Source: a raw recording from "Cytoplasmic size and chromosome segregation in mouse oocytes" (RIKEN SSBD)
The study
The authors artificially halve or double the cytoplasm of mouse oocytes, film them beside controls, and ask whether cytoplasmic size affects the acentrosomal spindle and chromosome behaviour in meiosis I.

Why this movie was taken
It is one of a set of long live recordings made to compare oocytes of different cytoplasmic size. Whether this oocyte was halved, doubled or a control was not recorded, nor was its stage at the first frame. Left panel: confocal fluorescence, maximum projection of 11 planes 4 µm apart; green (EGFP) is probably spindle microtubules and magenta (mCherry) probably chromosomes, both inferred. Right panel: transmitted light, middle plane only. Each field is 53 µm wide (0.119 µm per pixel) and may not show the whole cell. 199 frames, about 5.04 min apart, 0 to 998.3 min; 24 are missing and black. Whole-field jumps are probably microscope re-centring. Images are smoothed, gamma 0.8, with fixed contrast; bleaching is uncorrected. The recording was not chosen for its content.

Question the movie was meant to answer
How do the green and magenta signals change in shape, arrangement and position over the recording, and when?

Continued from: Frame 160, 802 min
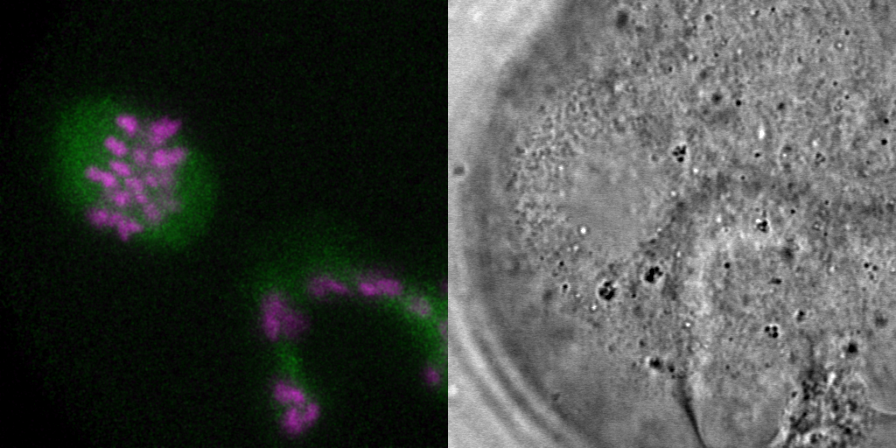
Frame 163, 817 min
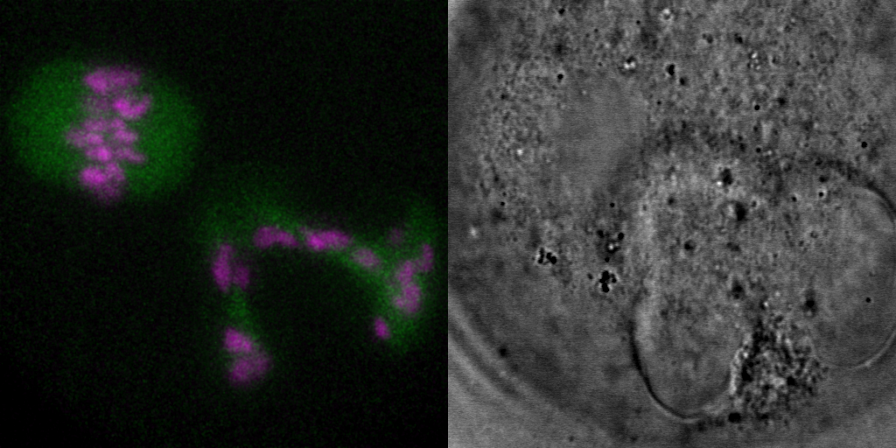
The oocyte is still holding metaphase II, and its spindle has turned back toward a side view, so the plate looks more edge-on again. About 16–18 chromosomes are spread across the spindle at 807 min. By 817 min they form one band, mostly 7–8 µm thick, with microtubules clear on both sides. This supports tilt rather than lost alignment at 802 min, although the projected length stays near 23 µm, so some real tightening at the equator may contribute. No chromatid sets have separated.

The spindle axis also turns by about 25° in projection and its centre moves about 2–3 µm closer to the polar-body chromosomes. Actin-driven movement could do this, as could rolling of the oocyte relative to its polar body.

More of the polar body is now in view: its microtubule band runs from one lobe into the other, with chromosomes clustered in both. This strengthens the idea that the cell's folded shape bends the array and hinders bipolar organization.

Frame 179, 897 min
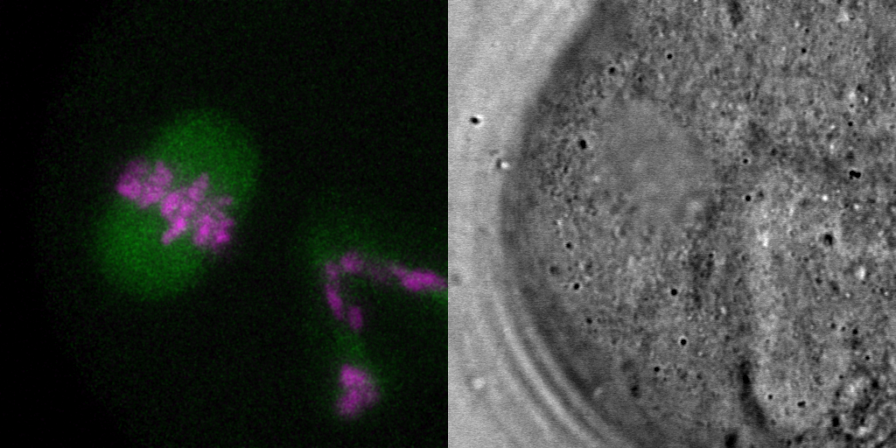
The oocyte is still in a metaphase II-like arrest, but its spindle is swinging around inside the cytoplasm. The spindle keeps its axis until about 842 min, then turns unevenly, always in the same direction, by roughly 70° in projection. The fastest stretches are about 25° in ten minutes before 872 min and about 25–30° between 882 and 897 min. The polar body's bent array holds its orientation throughout, so this is not simple in-plane rotation of the whole oocyte-polar-body pair; pivoting within the cytoplasm, or of the oocyte relative to its polar body, fits better.

One pole faced the outer cortex at 832 min; by 897 min the spindle lies more nearly alongside it, its centre perhaps 3 µm closer. In other mouse oocytes, Arp2/3-driven actin flow and chromosome-derived Ran-GTP hold the metaphase II spindle near the cortex, and similar forces may act here.

Several chromosomes stray about 4–5 µm toward one pole at 832–842 min. The band looks broadest at 857–862 min, when the spindle also looks shortest, so tilt contributes, and by 897 min it is back to roughly 7 µm thick. Some alignment may still be being corrected. No chromatid sets separate.

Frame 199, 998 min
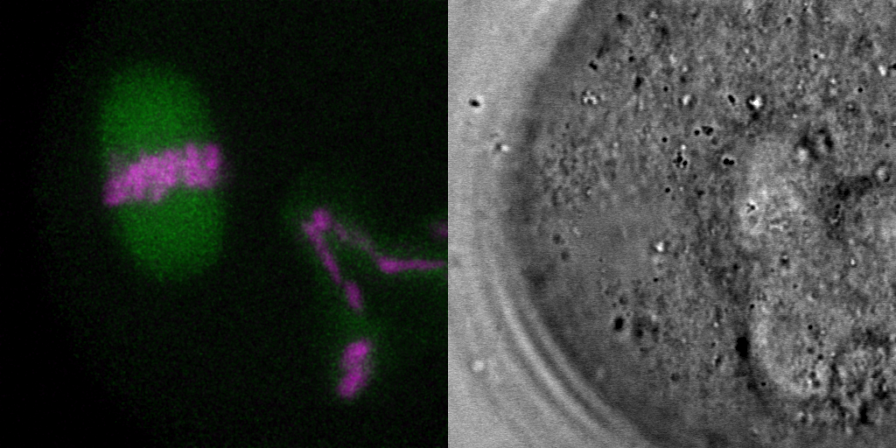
The oocyte remains in metaphase II arrest, and its chromosomes form the tightest band seen in this second metaphase. The last strays are back at the equator by 933 min, when the band, about 7 µm thick overall at 897 min, has narrowed to about 5 µm. It stays tightest until about 963 min, then loosens slightly. The narrowing begins by 908–913 min, and the spindle's projected length rises alongside it, by about 7%, until 933 min. A more side-on view could account for much or all of this, although real correction of chromosome positions may contribute. No chromatid sets separate over five hours after the first plate, making arrest more convincing than slow metaphase.

The spindle pivots nearly 50° further until about 983 min, then nearly stops. Since the early plate its axis has turned through about 180° in one direction, so its two ends have exchanged places. It ends roughly parallel to the outer cortex and perhaps 2–3 µm nearer, consistent with actin-dependent cortical retention.

The polar body's chromosomes still form no plate. Their bent array sharpens into a narrow V, perhaps because the folded cell deforms further, although a changed viewing angle could look similar.

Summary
A mouse oocyte builds its meiotic spindle without centrioles: chromosomes and organizing centres nucleate microtubules, which motors then sort into two poles. This oocyte began at the germinal-vesicle stage, with chromatin around two nucleoli. Its nucleus had probably broken down between 10 and 20 min, and microtubules filled the space among the condensed chromosomes by 50 min. The mass stayed without clear poles until about 182 min, became an elongated bipolar spindle by 192–212 min and held a metaphase I-like plate by 328 min. In the last 45 minutes before anaphase it moved to the cortex with one pole leading. Homologues separated between 504 and 509 min, when separase normally cleaves arm cohesin. The spindle elongated to 529 min, then probably tilted, hiding much of cytokinesis. The midzone bridge had gone by 600 min, leaving a large polar body. Without rebuilding a nucleus, the oocyte assembled a second spindle, with a plate by 686 min or slightly earlier. It then stayed in a metaphase II-like arrest to 998 min while its spindle turned through about 180°, and the polar body's chromosomes never formed a plate.

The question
The movie answers this partly: order and timing are clear, position less so. The presumed chromatin changes from perinucleolar shells (0 min) to a dense mass (20–30 min), scattered bivalents on a microtubule ball (101 min), a broad belt (237–308 min), a narrow band (328 min), two sets (509–529 min) and a second plate (686–998 min). Presumed microtubules change from almost none to a ball, a barrel about 26–28 µm long, a midzone column and a second barrel of 23–26 µm. The first spindle's centre approached the visible membrane from about 22 µm (151 min) to 15–16 µm (222–429 min) and 10–11 µm (494 min). Tilt and rotation leave congression timing and events at 539–580 min uncertain, and abscission is not shown. One oocyte of unrecorded size class cannot show an effect of cytoplasmic size.

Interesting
1. The spindle waited about 16 µm from the membrane for over three hours, then reached the cortex pole-first within about 45 minutes of anaphase, swung some 35° as the homologues parted and divided obliquely under a folding cortex. The polar body was about 28–31 µm across, against roughly 23–29 µm in three other recordings of this set. Late arrival or the oblique axis may have enlarged it. I am fairly sure of the approach in projection, less of the cause. Whole-cell 3D imaging with actin and membrane markers, plus mild actin or formin-2 perturbation, could test it.

2. The polar body's chromosomes stayed on a bent microtubule array while the oocyte's aligned. The difference is clear. In another recording of this set, chromosomes in a rounder polar body did gather into a band on a bipolar-looking spindle, which favours folded shape over missing factors, though small volume or missing pole factors remain possible. Kinetochore and pole markers, reshaping polar bodies, or injecting oocyte cytoplasm could separate these.

3. The metaphase II spindle turned in one direction by about 180° in projection between 706 and 983 min, roughly 115–120° of it after 842 min, with pauses. Its plate looked tightest at 933–963 min, but its projected length rose as the plate tightened, so a more side-on view may explain this. Turning is fairly certain; pivoting independently of the oocyte, and any link to alignment, are guesses. Cortical landmarks, kinetochore tracking in 3D and Arp2/3 inhibition would test both.

